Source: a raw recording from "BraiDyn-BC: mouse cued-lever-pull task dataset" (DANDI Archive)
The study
Water-restricted, head-fixed mice learned over 15 sessions to pull a lever with the right forelimb within 1 s of a tone and hold it for water, while the whole dorsal cortex was imaged through the intact skull.

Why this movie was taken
One of many recordings collected to link cortex-wide activity with behaviour during learning; this excerpt was not chosen for its content. Awake female VGluT1-Cre::Ai162 mouse, 118 days old, training day 2. GCaMP6s in excitatory neurons reports population calcium, not single cells. Olfactory bulbs top, visual cortex bottom, left hemisphere left. Left panel: blue-excited fluorescence, fixed contrast. Right panel: blue minus violet dF/F (reduces blood-flow signals; some remain on vessels), relative to each pixel's 25th percentile in the clip, -7.7% (black) to +41.1% (white). 199 frames, 0-59.4 s, about 0.3 s each (9 raw frames averaged), so faster events are blurred. Scale not recorded. Tones (0.2 s) with successful pulls: 14.4, 22.6, 28.3, 33.8, 39.7, 52.0 s; water 0.2-0.3 s later. Tones with too short a pull, no water: 3.8, 10.7, 58.4 s. Other pulling bouts include 6.1-7.1, 9.5, 17.5, 19.0-19.2, 42.6, 44.0-46.5, 48.0, 54.1-54.4 s. Body movement (2 s means) was highest at 8-10 and 40-42 s.

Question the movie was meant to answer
Does cortical activity change around tones, pulls, water or body movement, and where and when?

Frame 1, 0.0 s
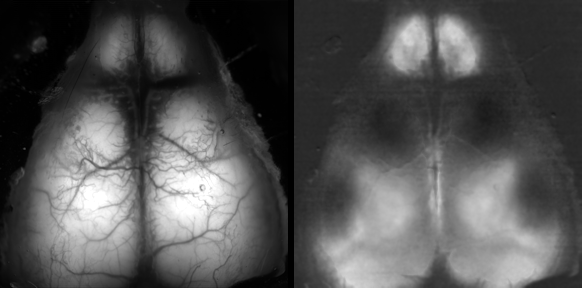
Under the intact skull lie the two hemispheres of dorsal cortex, with frontal motor areas behind the olfactory bulbs, somatosensory areas behind and lateral to them, and retrosplenial and visual areas at the back. Excitatory VGluT1 neurons carry GCaMP6s, which brightens when spiking and synaptic input raise their calcium, so each patch sums the somata, dendrites and axons of many cells. From other work, a cued forelimb pull engages the contralateral, here left, motor and forelimb sensory cortex, while licking, reward and arousal recruit wider areas, often on both sides. The experiment asks which of these responses appear at day 2, when the tone-pull-water link is still being learned.

No tone has occurred yet, but a lever pull is recorded at 0.0 s and the cortex is not silent. Calcium is raised in both olfactory bulbs, medial parietal-somatosensory cortex and posterior, probably visual, cortex, while frontal motor cortex and a lateral, probably whisker (barrel), patch sit near baseline on both sides. The parietal-somatosensory band lies just medial to the barrel patch and reaches forward beside it, as forelimb, hindlimb and trunk cortex do (coordinates in PMC10097678), so limb and postural feedback is a likely source. Similar activity in the two hemispheres means right-forelimb input alone cannot explain it; callosal coupling and shared thalamic or neuromodulatory drive probably contribute, and sniffing may act on the bulbs. The streaks along the midline sinus are probably residual blood signal. One frame cannot show whether activity is rising or falling.

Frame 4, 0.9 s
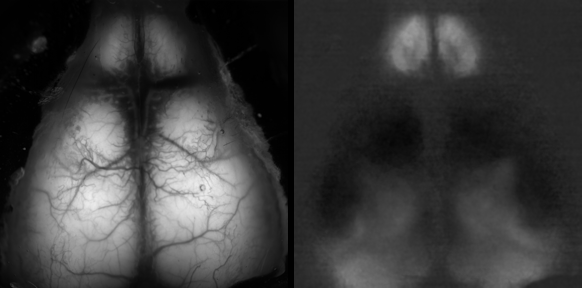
The excitatory populations of dorsal cortex are quieting together after the lever pull recorded at 0.0 s and before any tone. Calcium in medial parietal-somatosensory cortex falls from about 28% to 5% over 0.9 s, slowly at first and then more steeply after 0.3 s, and posterior cortex falls from about 29% to 12%. Frontal motor and lateral sensory areas sink from near baseline to below it. The raw parietal fluorescence dims too, so the drop is not created by the violet correction. Because GCaMP6s itself takes on the order of a second to decay, spiking probably fell faster than this, perhaps before the clip began.

Both hemispheres decline nearly in step, which fits the loss of limb feedback as the pull ends, or a shared drop in thalamic or neuromodulatory drive. The olfactory bulbs dim less, from about 27% to 15%, suggesting that sensory or respiratory input still sustains them.

The midline streaks are largely gone by 0.3 s, although the brain stays put to within a tenth of a pixel, so a brief vessel signal remains more likely than a head shift.

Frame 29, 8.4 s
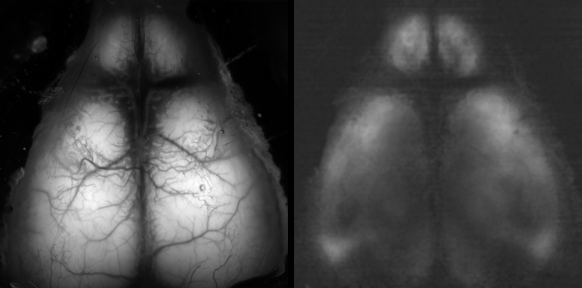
The cortex moves between two opposed, nearly mirror-symmetric activity patterns, and the first swing precedes the tone. After a trough near 1.2 s, excitatory populations in frontal motor and lateral, probably whisker, cortex switch on within 0.6 s and pulse again at 3.3 s, while medial parietal-somatosensory cortex and the olfactory bulbs stay near baseline or below. No pull is listed and body movement is low, about 0.3 of the session average, so this looks like an internal or whisking-related state. A single falling arousal drive is too simple; shifting network balance fits better.

Frontal and whisker cortex are still active around the 3.8 s tone and brief 4.0 s pull, and by 4.2 s parietal and retrosplenial cortex have joined. The activity recedes soon after, lingering in right lateral cortex at 4.8 s, while the bulbs climb from baseline to about 15% by 5.1 s without water. Tone, movement and spontaneous change cannot be separated from one trial. Most cortex is quiet by 6.0 s, except posterolateral patches, possibly auditory or association cortex.

During and just after the 6.1-7.1 s pulling, bilateral parietal-somatosensory bands rise modestly while medial frontal cortex dips, without the left bias expected of a right-forelimb pull. By 8.1-8.4 s, as body movement peaks, anterolateral cortex activates on both sides, probably orofacial sensorimotor areas.

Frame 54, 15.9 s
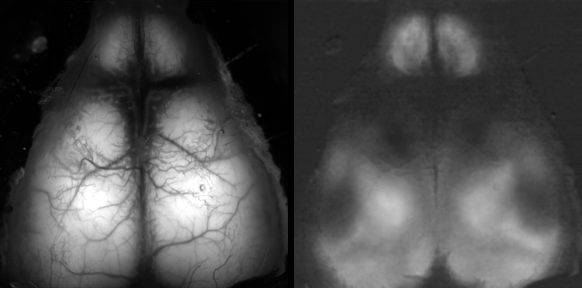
The cortex goes from near-silence to widespread activation around the first rewarded trial. As the 8-10 s movement ends, anterolateral activity fades. The unrewarded 10.7 s tone and brief pull coincide with a small, short response: by 10.8-11.1 s posterolateral patches reach about 14%, parietal-somatosensory bands 5-10% on both sides and the bulbs about 19%, while frontal cortex sinks. By 12.0 s almost all dorsal cortex is quiet again. Anterolateral sensorimotor populations switch on from 12.6 s, before the next tone, so that rise is spontaneous or reflects unlisted movement.

At 14.7 s, just after the tone and pull and around water delivery, excitatory activity is widespread, with a small focus in left medial parietal-somatosensory cortex. The bulbs, near baseline at the tone, climb to about 16% by 15.6 s. By 15.9 s the focus is strong in both hemispheres, about 29% on the left and 24% on the right, posterior cortex has joined, and medial frontal cortex is low although the mouse is still pulling. Raw parietal fluorescence brightens too.

The left lead lies far back, probably in hindlimb-trunk cortex; the forelimb part of the band is slightly stronger on the right, so simple right-forelimb feedback does not explain it. The motif is about as strong as at 0 s, so reward alone cannot explain it, though pulling, licking or reward may amplify it.

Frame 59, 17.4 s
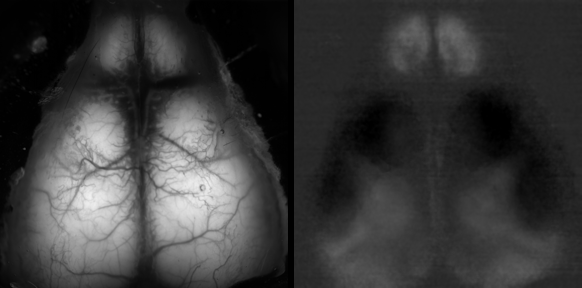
The widespread activation after the first reward shuts down in sequence, front before back. Parietal-somatosensory populations hold their calcium high until about 16.5 s, while posterior, probably visual, cortex is still rising to about 28%, and the left parietal excess evens out across the hemispheres, so any one-sided contribution was brief. Meanwhile frontal motor cortex is already sinking, slightly deeper on the right at first. Parietal and posterior activity then falls steeply, mostly between 16.8 and 17.1 s, with raw parietal fluorescence dimming too, and the bulbs fade last.

The order fits the lever record. Frontal activity falls while the mouse still pulls, and parietal activity halves near 17.0 s, about 0.7 s after pulling ends at 16.3 s. Limb and postural feedback during the pull therefore probably sustains it; the lick contacts, logged only at 14.7-14.9 s, are too early to mark the collapse. Slow GCaMP6s decay alone would not give a plateau followed by a sharp drop. Frontal and lateral sensory cortex end well below their baseline on both sides; lost excitation probably dominates, although residual blood-volume change could deepen the trough.

Just before the 17.5 s pull, left motor cortex shows no preparatory rise at this resolution.

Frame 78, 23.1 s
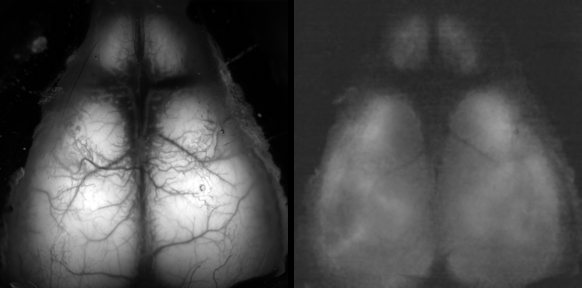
Frontal and anterolateral excitatory populations are already strongly active before the second rewarded tone, and activity becomes cortex-wide only after it. The isolated 17.5 s pull is followed by a small bilateral parietal-posterior bump at 17.7 s. From near-silence at 18.3 s, the brief 19.0-19.2 s pulls coincide with a modest broad rise, strongest in left forelimb-parietal cortex, about 8% against 3% on the right, the side expected for the right paw. By 20.7 s the whole cortex is deeply quiet. Frontal and lateral, probably whisker, patches then build on both sides by 21.3 s. They give way to an intense anterolateral band at 22.2 s, 0.4 s before the tone, while the bulbs fall to baseline.

That early rise cannot be a tone or water response. No pull is listed and body movement is low, so it probably reflects orofacial movement that a load sensor would miss, or a shift in internal state; learned anticipation is possible but unproven at day 2. By 23.1 s, after tone, pull and water, parietal and posterior cortex have joined, the bulbs have recovered, and the anterolateral peak has eased.

A left parietal streak appears again, but it exceeds the right by only about 2% on a much larger bilateral response, so a right-forelimb contribution remains only plausible.

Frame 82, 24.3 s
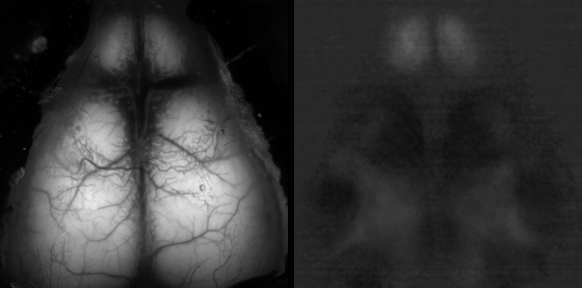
The cortex repeats the front-before-back shutdown seen after the first reward, but faster. At 23.4 s, under a second after the tone and around 0.5 s after water, parietal-somatosensory populations peak on both sides while medial frontal cortex is already falling. By 23.7 s anterolateral activity has faded too, leaving parietal activity with arms reaching laterally around a quiet, probably whisker, patch. This activity then fades, and by 24.3 s most cortex is near or below baseline, about 1.7 s after the tone versus 2.7 s on the first rewarded trial. Raw parietal fluorescence also dims, and the bulbs again outlast the cortex.

The shorter response matches the shorter pull, which ends 0.8 s after the tone here and 1.9 s after it on the first trial. Both times parietal activity halves about 0.7 s after pulling ends. This suggests that frontal-lateral networks act around the start of the pull and that limb sensory networks stay active while the paw works the lever. Reward is not shown to cause it, and the variable duration argues against a fixed response to water.

The left parietal streak again becomes bilateral within 0.3 s, so any right-forelimb signal is brief.

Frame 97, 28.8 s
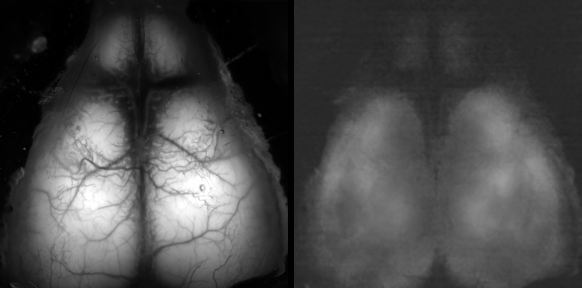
The cortex drops into a deep trough, recovers through two different frontal-lateral patterns, and then becomes broadly active around the third rewarded trial. By 25.2 s, excitatory activity is far below baseline, deepest anterolaterally, and the bulbs have faded too. At 25.8 s, without a listed tone or pull, medial frontal cortex and the lateral patch that was silent at 24.3 s switch on together on both sides, the patch more strongly on the right. Barrel cortex projects strongly to whisker motor cortex and their joint activity promotes spontaneous whisking (PMC5196025), so this supports the patch being whisker cortex, perhaps during whisking.

That pattern wanes by 26.4 s. Anterolateral, probably orofacial-motor, populations are strong by 27.0 s and still active just before the tone. Such activity has now preceded all three rewarded tones. Here body movement is low, about 0.2-0.3 of the session average, whereas at 8.4 s it accompanied the movement peak, so whole-body movement is not required; a quiet, ready state or small face movements could explain it, and specific anticipation is unproven.

By 28.8 s, after tone, pull and around water, parietal and posterior cortex join, with raw fluorescence brightening. The parietal-somatosensory response is slightly stronger on the right, which weakens the case for a consistent left, right-forelimb signal.

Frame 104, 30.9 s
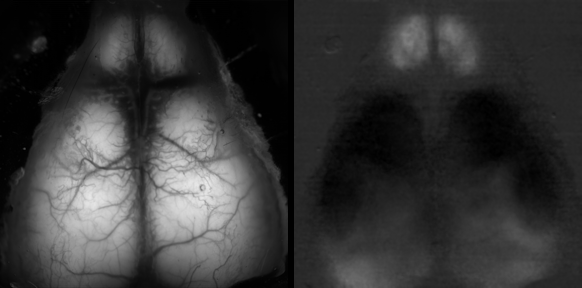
The cortex repeats its front-to-back shutdown for a third rewarded trial, while the olfactory bulbs switch on. By 29.1 s, under a second after the tone, parietal-somatosensory populations strengthen in both hemispheres. A right lateral focus persists, but the medial peaks are even by 29.4 s, as frontal activity falls in mid-pull. By 30.0-30.3 s, activity centres on posterior, probably visual, cortex and a right-biased band behind the quiet, probably whisker, patch. That band probably lies in lateral visual or association cortex; it is late for a simple tone response. Most cortex then falls steeply from 30.3 s, with frontal and lateral areas far below baseline by 30.9 s and posterior remnants persisting. Raw parietal fluorescence dims too.

This shutdown takes about 2.6 s after the tone, close to the first trial, and the pull was almost as long, ending at 30.1 s. Parietal activity again halves about half a second after pulling ends, so pull length is a good candidate for what sets the duration.

The bulbs climb from near baseline at 28.8 s to about 16% by 30.3 s, so they do not simply echo cortical calcium. Sniffing is plausible, since sniff bursts raise mitral and tufted calcium even in clean air (PMC3610170). Similar rises followed the unrewarded tones at 3.8 and 10.7 s, so drinking is not needed.

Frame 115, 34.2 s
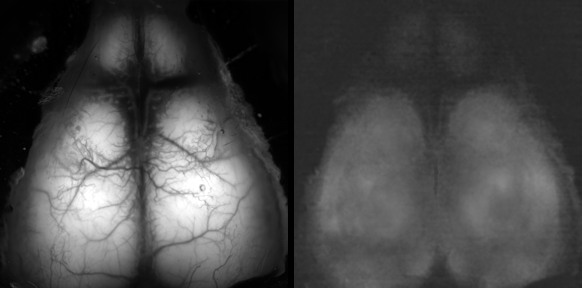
Dorsal cortex goes from a deep trough to broad activation across the fourth rewarded trial, this time without a strong build-up beforehand. By 31.5 s the trough has spread backward, sparing mainly a left posterior patch, and the bulbs have lost their plateau within 0.6 s, as if sniffing-related input stopped. Lateral and frontal cortex rebound briefly at 31.8 s, and small paired frontal foci appear at 33.0 s but fade. At 33.6 s, around the tone, parietal-somatosensory populations are well below baseline on both sides.

In the next frame, at 33.9 s, frontal motor and lateral, probably whisker, populations jump from near baseline to about 10% on both sides, while parietal cortex is only beginning to rise. By 34.2 s, after tone, pull and about when water arrives, parietal cortex has caught up, all regions are active and raw fluorescence brightens. The anterolateral activity seen before earlier rewarded tones is therefore not required for success. The jump is too early for water and follows a quiet second, so it ties frontal and whisker cortex to the tone or pull onset, with limb sensory cortex following. Tone, pull and arousal remain inseparable. The parietal foci are nearly even across hemispheres, again arguing against a consistent left forelimb lead.

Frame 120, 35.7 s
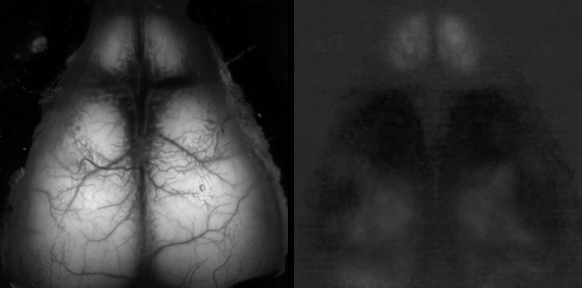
The cortex repeats its front-to-back shutdown for a fourth rewarded trial, so this ordered sequence now looks like the most reproducible response around reward. By 34.5 s medial frontal activity is already easing while parietal-somatosensory populations strengthen. These peak at 34.8 s, about 23%, with arms of activity skirting the quiet, probably whisker, patches, and the two sides are nearly even, again giving no lasting left, right-forelimb signal. Pulling ends at 34.8 s, and parietal activity then falls, slowly to 35.1 s and steeply after, as raw fluorescence dims. By 35.7 s, 1.9 s after the tone, frontal cortex is far below baseline and only weak parietal and posterior remnants persist. Peak at the end of pulling and half-fall 0.6 s later fit a limb-feedback signal.

The olfactory bulbs rise modestly from 34.5 s, to about 8%, and stay active as cortex falls silent. This repeats the third trial and fits a sniffing or breathing change around the trial. Body movement is above average at 34-36 s (1.5), so posture or licking may contribute to the parietal peak as well as the pull.

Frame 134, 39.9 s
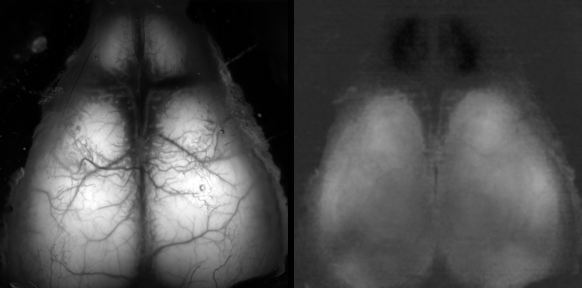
The cortex rebuilds from a deep trough into a strong frontal-lateral state before the fifth rewarded tone, then recruits the rest of dorsal cortex around the trial. After excitatory activity bottoms out at 36.3 s, paired lateral, probably whisker, patches and weak medial frontal foci emerge together between 36.9 and 37.5 s. They intensify sharply between 37.8 and 38.4 s, when no pull is listed, while parietal cortex lags. This repeats the 25.8 s pairing. The frontal foci lie about where barrel cortex projects to whisker motor cortex (PMC5196025), and body movement is low, about 0.2-0.3 of the session average, so whisking in an otherwise still animal fits, though rising arousal or timed anticipation cannot be excluded.

At 39.6 s, as the tone starts, there is no further rise; by 39.9 s, just after the pull and near water delivery, parietal and posterior populations have joined and raw fluorescence brightens. That is early for a water response, so tone, pull or the start of the 40-42 s movement is likelier. Neither side shows a clear left forelimb focus.

The olfactory bulbs move oppositely, from active to about 5-6% below baseline by 38.1 s, and stay there, in raw fluorescence too. Reduced sniffing drive is possible, though blood signal may deepen the dip.

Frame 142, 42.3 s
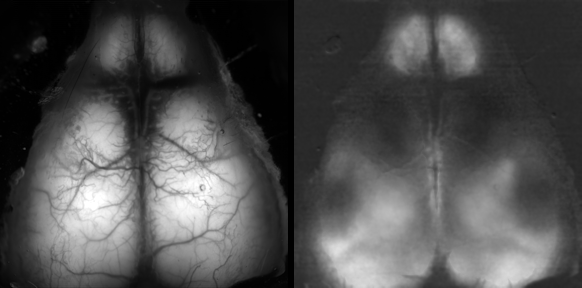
Activity passes from front to back for a fifth rewarded trial, but this time posterior cortex switches on instead of falling silent. Medial frontal activity eases by 40.2 s as parietal-somatosensory populations join. By 40.8 s these are strong on both sides with arms skirting the quiet, probably whisker, patches, while frontal cortex drops, although pulling lasts to 41.3 s. Parietal activity dips at 41.1 s and climbs again to about 26% at 41.7 s. Posterior, probably visual, and posterolateral association areas then rise steeply, from about 14% at 41.4 s to 25% at 42.0 s, and are still climbing at 42.3 s, 2.6 s after the tone.

This late rise is too slow for a simple tone response and comes after the main pull has ended. It overlaps the 40-42 s movement, nearly twice the session average, and in other mouse work movement and arousal change activity in visual and other sensory cortex (PMC11136495), so sustained movement probably contributes. The sequence is therefore better called a front-to-back handover than a simple shutdown.

The bulbs swing from below baseline at 39.9 s to about 13% by 41.7 s, after tone, pull and water alike, which fits renewed sniffing. The midline streaks are probably vessel signal.

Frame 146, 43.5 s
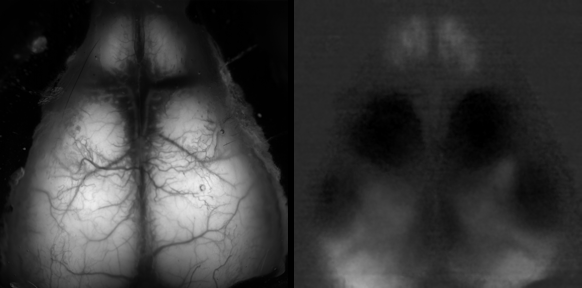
The cortex completes the delayed shutdown of the fifth rewarded trial. Parietal and posterior, probably visual, populations hold a plateau to about 42.9 s, with posterior calcium reaching about 35% at 42.6 s. Midline, probably retrosplenial, cortex is already dimming by 42.9 s while the parietal areas beside it persist. Activity then collapses by 43.5 s, 3.8 s after the tone, leaving frontal motor cortex far below baseline, the probable whisker patches low and posterior remnants last. Raw parietal fluorescence dims too. The collapse was therefore postponed rather than absent.

The plateau outlasts the main pull by almost two seconds, so pulling alone does not sustain it. Body movement stays above average after 42 s (1.4 in the 42-44 s mean) and a further pull comes at 42.6 s, so continued movement and arousal are likely supports, with slow GCaMP6s decay contributing. The 42.6 s pull brings no left frontal response, and the forelimb part of the band rises on the right, to about 20% against 12% on the left. Pulling therefore does not reliably recruit left motor or forelimb cortex visibly here.

The bulbs fall in step with cortex this time, suggesting that sniffing and cortical drive ended together.

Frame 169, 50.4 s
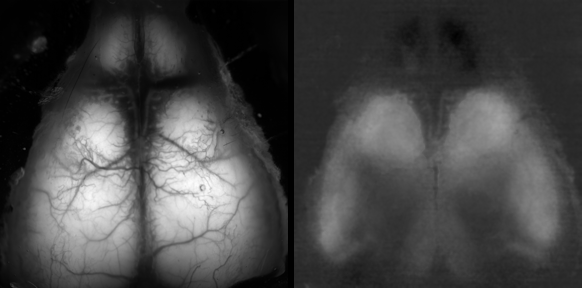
The cortex passes from a parietal-posterior state to a frontal-lateral one without any tone or water. Within 1.2 s of the collapse, and during the 44.0-46.5 s pulling, parietal-somatosensory and posterior populations are strong again on both sides while frontal motor cortex stays low. The parietal motif therefore does not need reward, and repeated pulling, with its sensory feedback and above-average body movement, may sustain it. Parietal foci, slightly stronger on the left, outlast posterior activity to 45.9 s, then fade by 47.1 s, about half a second after the pulling ends.

Anterolateral, probably orofacial, cortex switches on first, at 47.4 s, and frontal motor and lateral populations join around the 48.0 s pull, all bilaterally. Activity narrows to anterolateral cortex at 49.2 s. By 50.4 s, 1.6 s before the tone, frontal motor and probable whisker cortex are both strong, with raw frontal fluorescence brighter, resembling 38.4 s. Body movement is again low (0.3-0.4), so whisking or a quiet, alert state fits better than whole-body movement; anticipation remains unproven.

The bulbs are active with the parietal state, then below baseline with the frontal-lateral one. A shared state or breathing change probably links them, and water is not required.

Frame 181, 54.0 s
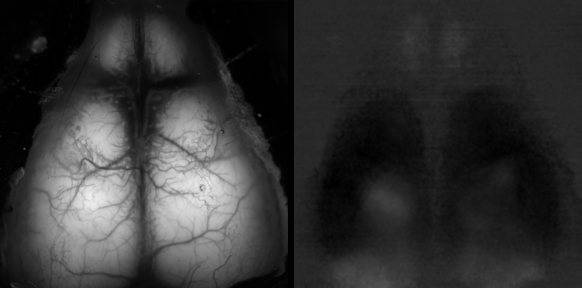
The sixth rewarded trial repeats the front-to-back handover, with the most persistent left-sided parietal response so far. Frontal motor and lateral, probably whisker, populations surge to their strongest level yet at 51.3 s, about 25% and 20%, 0.7 s before the tone and with body movement low, and are already easing as the tone arrives. By 52.2 s, just after tone and pull and near water, almost all dorsal cortex is active. Frontal activity drops to about 5% by 52.8 s and to baseline by 53.4 s, exposing parietal and posterior, probably visual, activity. By 54.0 s, 2 s after the tone, frontal and lateral cortex are far below baseline, and raw fluorescence has dimmed.

A compact left parietal focus is visible from 52.2 s, stays near 20% against 13% on the right to 53.1 s, and still outlasts its right counterpart at 54.0 s, more than a second after pulling ends. It lies far back, probably in hindlimb-trunk cortex, while the forelimb part of the band is not stronger on the left. Posture is thus as likely a cause as right-forelimb feedback.

The bulbs swing from below baseline at 52.2 s to about 8% by 53.1 s, then fade by 54.0 s. A bulb rise has now followed every tone, rewarded or not, fitting a sniffing or breathing change tied to the trial rather than to water.

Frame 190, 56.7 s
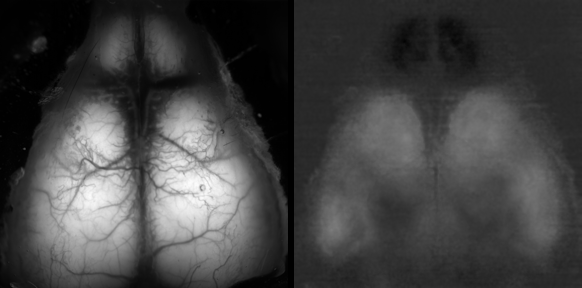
The cortex switches again from a parietal to a frontal-lateral state, without tone or water. Around the 54.1-54.4 s pulls, frontal and lateral populations climb from their trough to near baseline, and right parietal-somatosensory cortex catches up with the left by 54.6 s, with the forelimb part of the band now stronger on the right. The persistent left focus thus ends in a bilateral response, which does not favour a purely right-forelimb signal. Parietal activity mostly fades by 55.2 s.

By 55.8 s frontal motor cortex is active on both sides while parietal cortex is below baseline. At 56.1 s, with no listed pull, frontal foci and lateral, probably whisker, patches are active together in both hemispheres. At 56.4 s the right patch weakens to about 4% while the left stays near 11%, together with a compact left medial frontal focus, and by 56.7 s the two sides match again. That focus lies about where barrel cortex projects to whisker motor cortex (PMC5196025), so the same-side pairing fits linked whisker motor and sensory areas, perhaps during a brief bias in whisking or contact. It is a passing asymmetry within a bilateral state.

The bulbs drop below baseline by 55.5 s, again accompanying the frontal-lateral state, which supports a shared state or breathing change.

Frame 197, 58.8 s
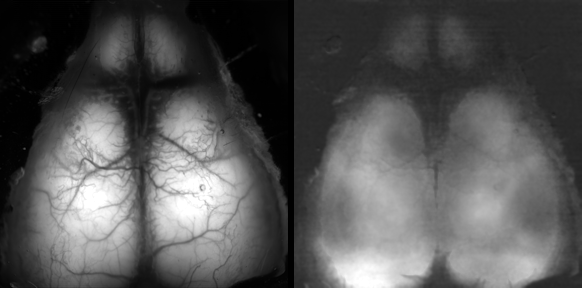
An unrewarded trial recruits parietal and posterior cortex after a frontal-lateral state, so neither water nor a completed pull is needed to launch this. Frontal motor and lateral, probably whisker, populations stay active on both sides beforehand, with low body movement; the bilateral whisker patches stand out at 57.3 s, and parietal-somatosensory cortex stays at or near baseline until 57.6 s. By 58.2 s activity is almost uniform, with parietal and posterior cortex recruited. The rise has begun by 57.9 s, before the 58.4 s tone, although the 58.2 s average may overlap it, so movement or arousal before the tone is likely.

By 58.5 s posterior, probably visual, cortex climbs steeply, more on the left, reaching the top of the scale there by 58.8 s, when parietal foci stand out at about 26% on both sides and raw fluorescence brightens. Frontal activity persists, with only a slight dip in left medial cortex. No pull has been recorded since the tone, but the lick sensor is touched at 58.8 s and body movement is above average, so movement-related arousal could boost visual and limb cortex here, as suggested for 42 s.

The bulbs rebound from 6% below baseline at 57.6 s to about 5% above without water, so their rises probably reflect breathing or sniffing tied to movement or task engagement rather than consumption.

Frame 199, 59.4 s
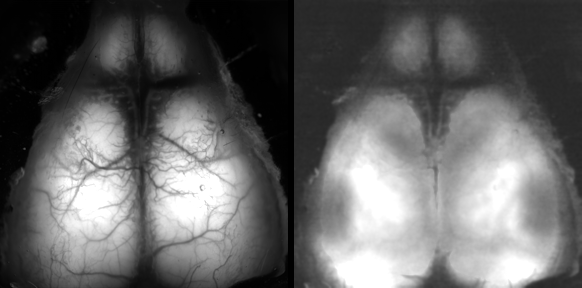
The unrewarded trial drives parietal-somatosensory cortex to its strongest response in the clip, so water is not needed for it. By 59.1 s excitatory populations reach about 36% on both sides, and by 59.4 s, 1 s after the tone, broad parietal bands reach the top of the scale, with raw fluorescence brighter too. Posterior, probably visual, cortex is also at the top of the scale and the right side has caught up.

The only pull logged after this tone comes at 59.3 s, when most of the rise has already happened, so right-forelimb feedback cannot have started it. The bands are even across hemispheres at 59.1 s, and the larger left area at 59.4 s is read from a signal at the limit of the display. Body movement, which is above average, licking at 58.8 s, arousal or the tone are likelier drives. Medial frontal and anterolateral cortex rise as well, to about 20% and 25%, with the probable whisker patches lower, so this is near-global activation and no handover or shutdown is seen before the clip ends.

The bulbs strengthen to about 14% by 59.4 s without water, favouring breathing or engagement over consumption. Across this clip, broad activation accompanies most trials but is neither reward-specific nor reliably left-sided.

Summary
Dorsal cortex behaves as coupled, mostly mirror-symmetric networks of excitatory neurons, probably coordinated by callosal, thalamic and neuromodulatory input. Population calcium alternates between a parietal-posterior state (0 s, 45 s) and a frontal-lateral state (25.8, 38.4, 50.4, 55.8 s), with or without a tone or water. The parietal band, probably forelimb, hindlimb and trunk somatosensory cortex, follows body movement (r about 0.7 over 2 s means), while frontal motor and whisker cortex dominate when the body is still. In all six rewarded trials activity becomes broad soon after the tone (14.7, 23.1, 28.8, 34.2, 39.9, 52.2 s). Frontal activity then falls 0.4-2.4 s before parietal activity, which halves about 0.5-0.8 s after pulling ends in five trials and 1.9 s after in the fifth. The 58.4 s unrewarded trial gives the strongest response, near-global by 59.4 s and mostly before its pull. The olfactory bulbs rise after every tone and dip in most frontal-lateral states.

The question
Partly. Excitatory activity changes around every rewarded trial, cortex-wide and bilaterally (23.1, 34.2 s), passing from frontal-lateral to parietal-posterior areas over 2-4 s. At 33.9 s frontal and whisker cortex jump within a frame of the tone and pull, before limb cortex. Tone, pull and water fall too close together to separate with 0.3 s averages and GCaMP6s. Water is not required (59.4 s), and a tone with a brief pull can give only a small, short response (11.1 s). Activity often precedes the tone (22.2, 51.3 s) but need not (33.6 s). Body movement and pulling are the best correlates of parietal activity, including outside trials (44-46 s). Movement also overlaps anterolateral activity at 8.4 s and posterior activity at 42 s. No reliable left forelimb signal appears: 19.2 s is left-biased, but 42.6 s is right-biased.

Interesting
1. The bulbs rise within about 2.5 s of all nine tones, including three without water, and fall below baseline in several frontal-lateral states (38.4, 50.4, 55.8 s). Sniff bursts raise mitral and tufted calcium even in clean air (PMC3610170), so a breathing change is likely. I am fairly sure of the pattern and less sure of the cause. Record respiration, block the nostrils, and image calcium-insensitive GFP mice to exclude blood signal.

2. Activity hands over from front to back at a pace that roughly follows pull length: pulls ending 0.8-1.0 s after the tone give short responses and those ending 1.8-1.9 s after it give longer ones, with the fifth trial an exception. It could mark the change from starting a pull to holding and releasing, with limb feedback sustaining the parietal stage. I am fairly sure of the order and, with six trials, less sure of the cause. Align many trials to lever release, vary hold time and water delay, and silence frontal cortex.

3. The frontal-lateral state comes when body movement is lowest (0.2-0.4 of average at 21, 26-27, 37-39, 50-51 and 56-57 s) and often before a tone. Paired medial frontal and lateral foci, sometimes one-sided (56.4 s), suggest whisker motor and barrel areas. A similar axis, with bulbs and visual cortex opposed, appears in a companion mouse recorded without tones or water, so the task is not needed. I am moderately sure of the state and unsure that whisking drives it. Map areas by whisker stimulation, and track whiskers and pupil.

